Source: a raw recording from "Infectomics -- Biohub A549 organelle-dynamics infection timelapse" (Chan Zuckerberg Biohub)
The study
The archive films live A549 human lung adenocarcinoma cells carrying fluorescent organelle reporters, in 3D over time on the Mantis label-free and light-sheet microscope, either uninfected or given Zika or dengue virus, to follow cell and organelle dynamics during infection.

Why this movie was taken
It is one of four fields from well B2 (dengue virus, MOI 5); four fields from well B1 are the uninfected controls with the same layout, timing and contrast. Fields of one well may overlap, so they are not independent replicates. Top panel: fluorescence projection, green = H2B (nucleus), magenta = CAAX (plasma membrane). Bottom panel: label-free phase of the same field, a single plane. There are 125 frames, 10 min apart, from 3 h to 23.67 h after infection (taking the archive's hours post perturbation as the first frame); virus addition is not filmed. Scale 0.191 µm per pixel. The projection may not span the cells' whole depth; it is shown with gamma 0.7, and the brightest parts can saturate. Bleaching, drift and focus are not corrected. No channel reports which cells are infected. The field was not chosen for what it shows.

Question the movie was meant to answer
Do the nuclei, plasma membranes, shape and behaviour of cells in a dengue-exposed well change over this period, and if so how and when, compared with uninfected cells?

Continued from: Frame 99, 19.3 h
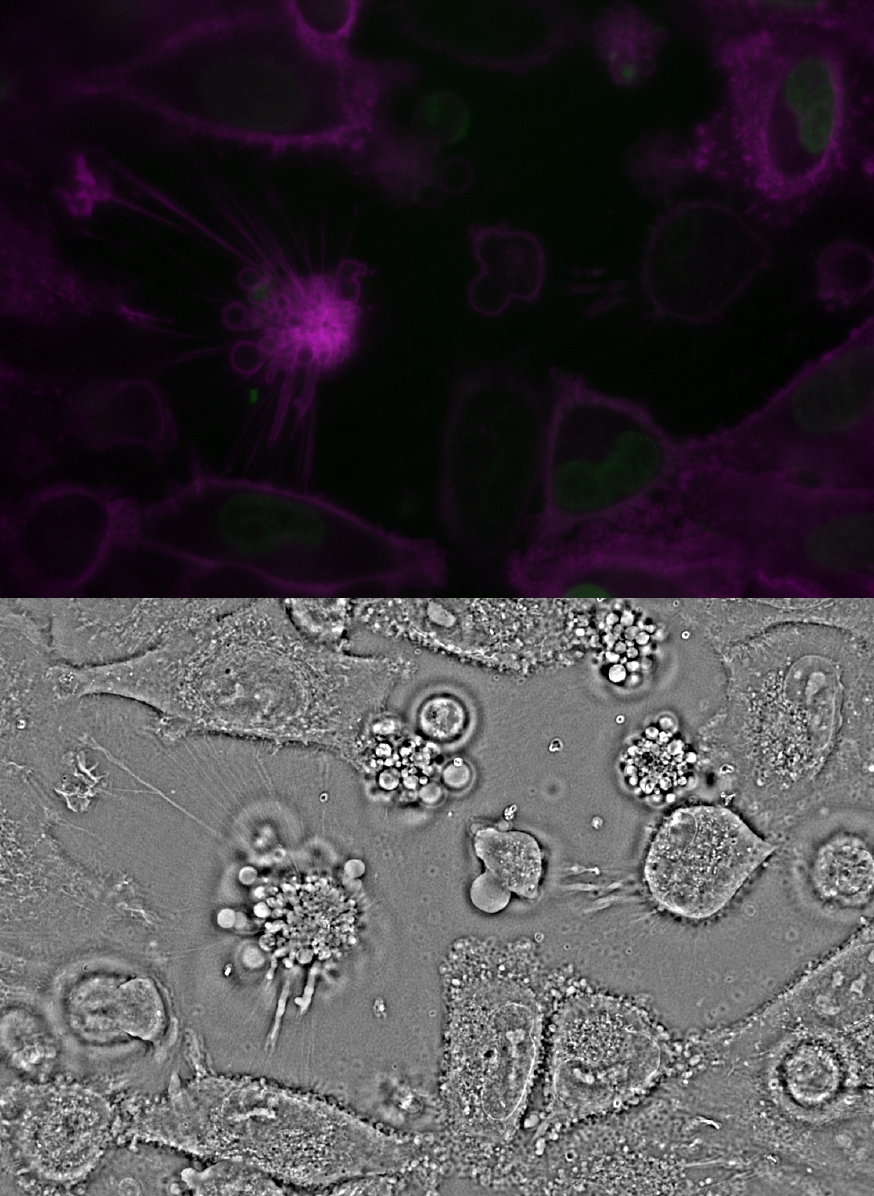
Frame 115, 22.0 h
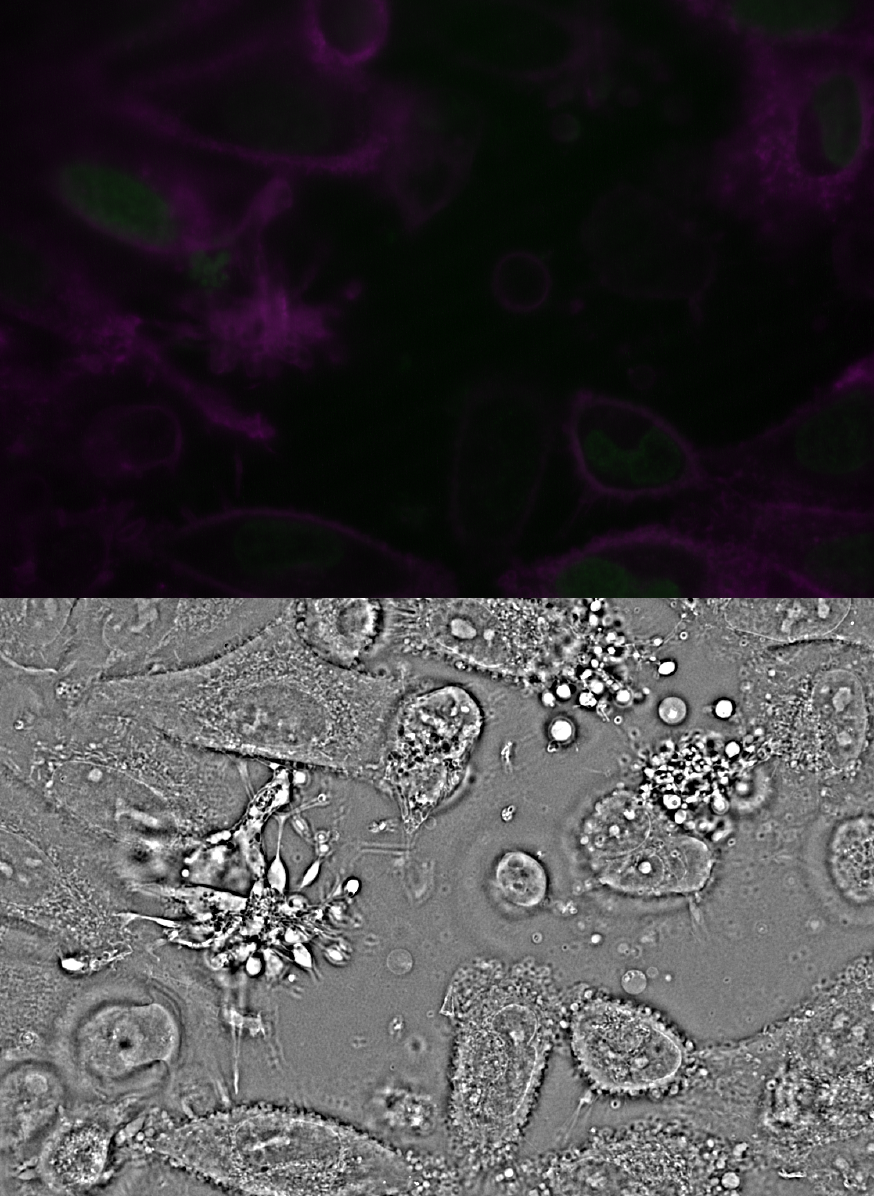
Survivors are reoccupying space vacated by dead cells. A neighbour with brighter H2B moves in from the left by 20.7 h, and its smooth, intact nucleus advances to the remains of the large spread cell. The corpse loosens from compact blebs into spindle-shaped fragments by 21.5 h, with a small, ragged H2B clump persisting at 22.0 h, supporting death. CAAX-rich processes lie among the fragments, so the neighbour may be pulling on or clearing them, but engulfment is not resolved; stretched apoptotic protrusions could look similar.

The binucleate-looking cell flattens again from about 21.2 h, so its rounding was not terminal. The central blebbed cell briefly spreads at 21.2–21.5 h, then rounds, implying residual adhesion and contractility. The vesicle cluster below the upper cell becomes a single, granular body with a foot, but this is not recovery: compact, crescent-shaped H2B pieces lie in it at 20.7–21.7 h, within a CAAX-bounded, vacuolated outline touching the upper cell. The fragments are either coalescing or being enclosed by that neighbour.

The lobed-nucleus cell below contracts into a beaded oval, so retraction continues. These mixed fates do not identify infection.

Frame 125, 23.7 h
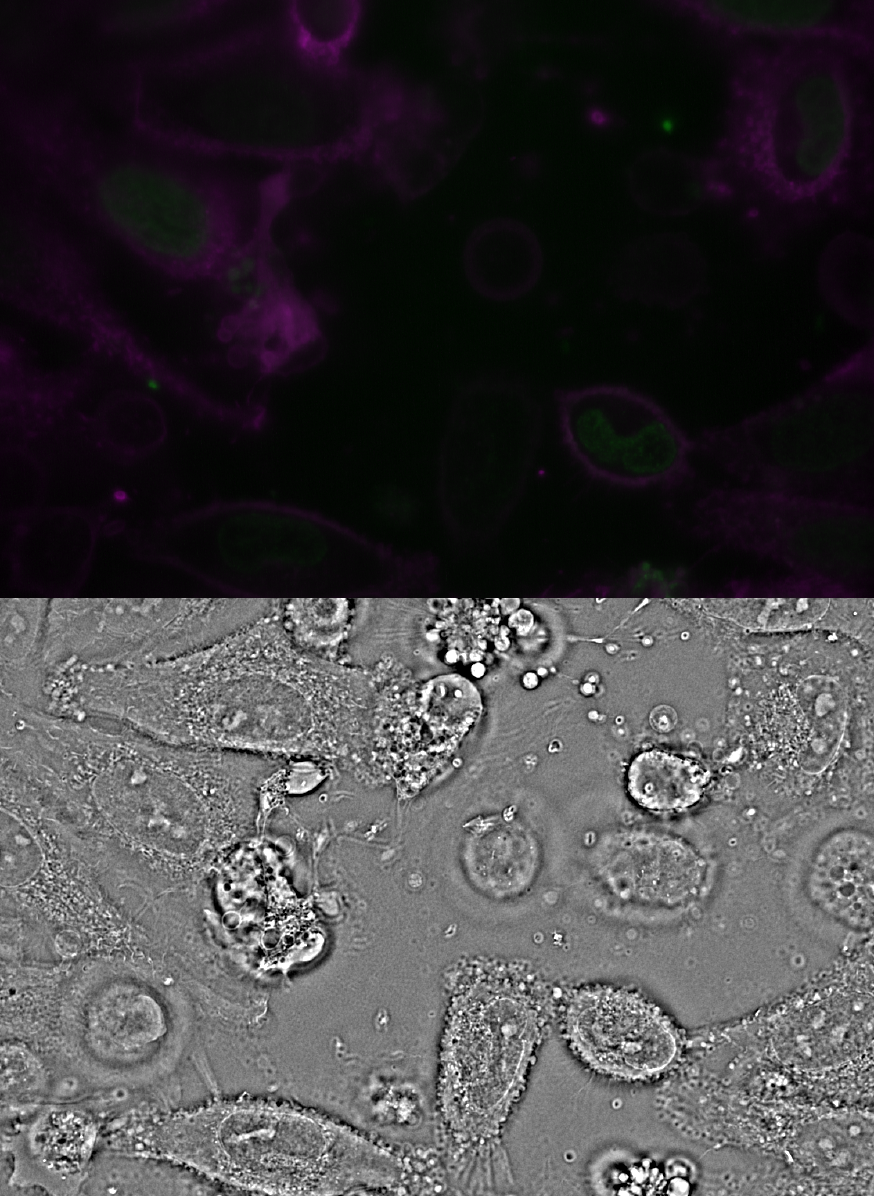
Death continues to spread while survivors hold the ground around the corpses. The beaded cell at the bottom edge collapses between 22.3 and 22.5 h, and ragged H2B clumps among its blebs at 23.7 h fit chromatin breakup. The granular cell at the top, still spread at 23.0 h, is a blebbing mass by 23.2 h, leaving retraction fibres.

The corpse at left reverses its loosening: its spindle-shaped fragments gather by 22.3–22.5 h into one compact, CAAX-rich body with a cluster of H2B granules at its edge. The neighbour's intact nucleus advances toward it. A lamella meeting the corpse is clear only at 22.3 h, when the fluorescence is briefly focused nearer the substrate, so when contact began is unknown. Pulling or partial engulfment is plausible, but enclosure is still unresolved. The upper-right vesicle cluster also condenses, into one round body, so fragments may partly coalesce by themselves.

The central cell's CAAX outline widens by about a third and stays smooth, suggesting osmotic swelling after blebbing rather than renewed spreading. The binucleate-looking cell draws in again.

Uninfected fields at these hours also hold beaded, rounded and blebbing cells, but almost none of the dense vesicle clusters seen here. Fragmentation, more than retraction, is therefore what sets the dengue-exposed field apart, though one well of each kind cannot prove the virus is the cause.

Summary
A549 cells hold a loose sheet by balancing actin-driven protrusion and adhesion against myosin contraction. From 3 to about 8 h this balance was dynamic: lamellae advanced and withdrew over neighbours, and one cell migrated. Another condensed its chromatin (4.2 h), rounded (4.7 h) and cleaved (4.8 h), forming two interphase nuclei by 5.3 h. The membrane border between them then faded and was gone by 8.0–8.2 h, leaving both nuclei in one spread body.

The balance then shifted toward retraction. Beaded margins spread by 10 h, and by 12.7 h cells were recoiling into spindles and domes, probably because contraction overcame weakened adhesion. Some re-spread, so retraction was partly reversible. From about 16 h, cells blebbed and fragmented asynchronously, with further collapses at about 17.2, 18.2, 19.2, 22.5 and 23.2 h, often within 10–20 minutes. H2B pieces in some corpses support apoptosis, though caspases were not reported. Survivors moved into vacated space, and by 23.7 h intact cells remained among rounded cells and corpses.

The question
This movie answers the question partly. Cells in this dengue-exposed field clearly change: the sheet is spread at 3.0–8.2 h, beaded at 10.0 h, contracting at 12.7 h, and retracted and dying at 18.0–23.7 h. Plasma membranes go from ruffled lamellae to blebs and rounded outlines, while nuclei mostly stay intact until a cell collapses. Falling H2B and CAAX signal cannot be read as loss of chromatin or membrane: it falls steeply in uninfected fields too, which fits bleaching and defocus.

Compared with three uninfected B1 fields, the two phases separate. Beading, narrowing into spindles and rounding appear in the controls over the same hours and to a similar degree, so retraction is not specific to dengue; light exposure or culture conditions are likely contributors. Dense vesicle clusters differ: after 17 h they cover on average 0.7–2.3% of the field in this and two other B2 fields, but 0.1% or less in the controls, which show blebbing and rounding with little such breakup. Fragmenting death is therefore associated with the dengue-exposed well.

Whether dengue causes it is not settled. There is one well per condition, its fields may overlap, and infected cells are unmarked. In other work, A549 cells given dengue virus type 2 at the same MOI showed no obvious change in morphology at 28 h [PMC3966871], so death this early may need a second stress, perhaps light, acting together with infection. Independent wells, unilluminated infected wells and a viral-protein stain are needed.

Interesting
1. The dividing cell became binucleate, most likely by furrow regression: the CAAX border seen between the daughters at 5.3–6.8 h shrinks to a short contact at 7.5 h and is gone by 8.2 h, and two nucleolus-bearing nuclei then share one outline. Fairly confident; later fusion of separated daughters is not excluded. Volumetric membrane imaging with a midbody marker, comparing frequency with controls, would test it.

2. Death follows at least two courses. Some cells retract for hours, whereas the large cell with perinuclear puncta is well spread at 19.0 h and fragmented by 19.3 h. I am confident of the difference in shape, but not of separate pathways. Caspase-3 and membrane-permeability reporters, caspase or ROCK inhibitors, and a viral-protein stain would tell whether pathway or infection explains it.

3. An epithelial neighbour may pull on or clear that corpse: it advances from 20.7 h, and scattered fragments gather into one body by 22.3–22.5 h. Low confidence, since engulfment is unresolved and other corpses also condense into single bodies. Differently labelled neighbours with a pH-sensitive corpse dye, with and without blocked phosphatidylserine, would test uptake.

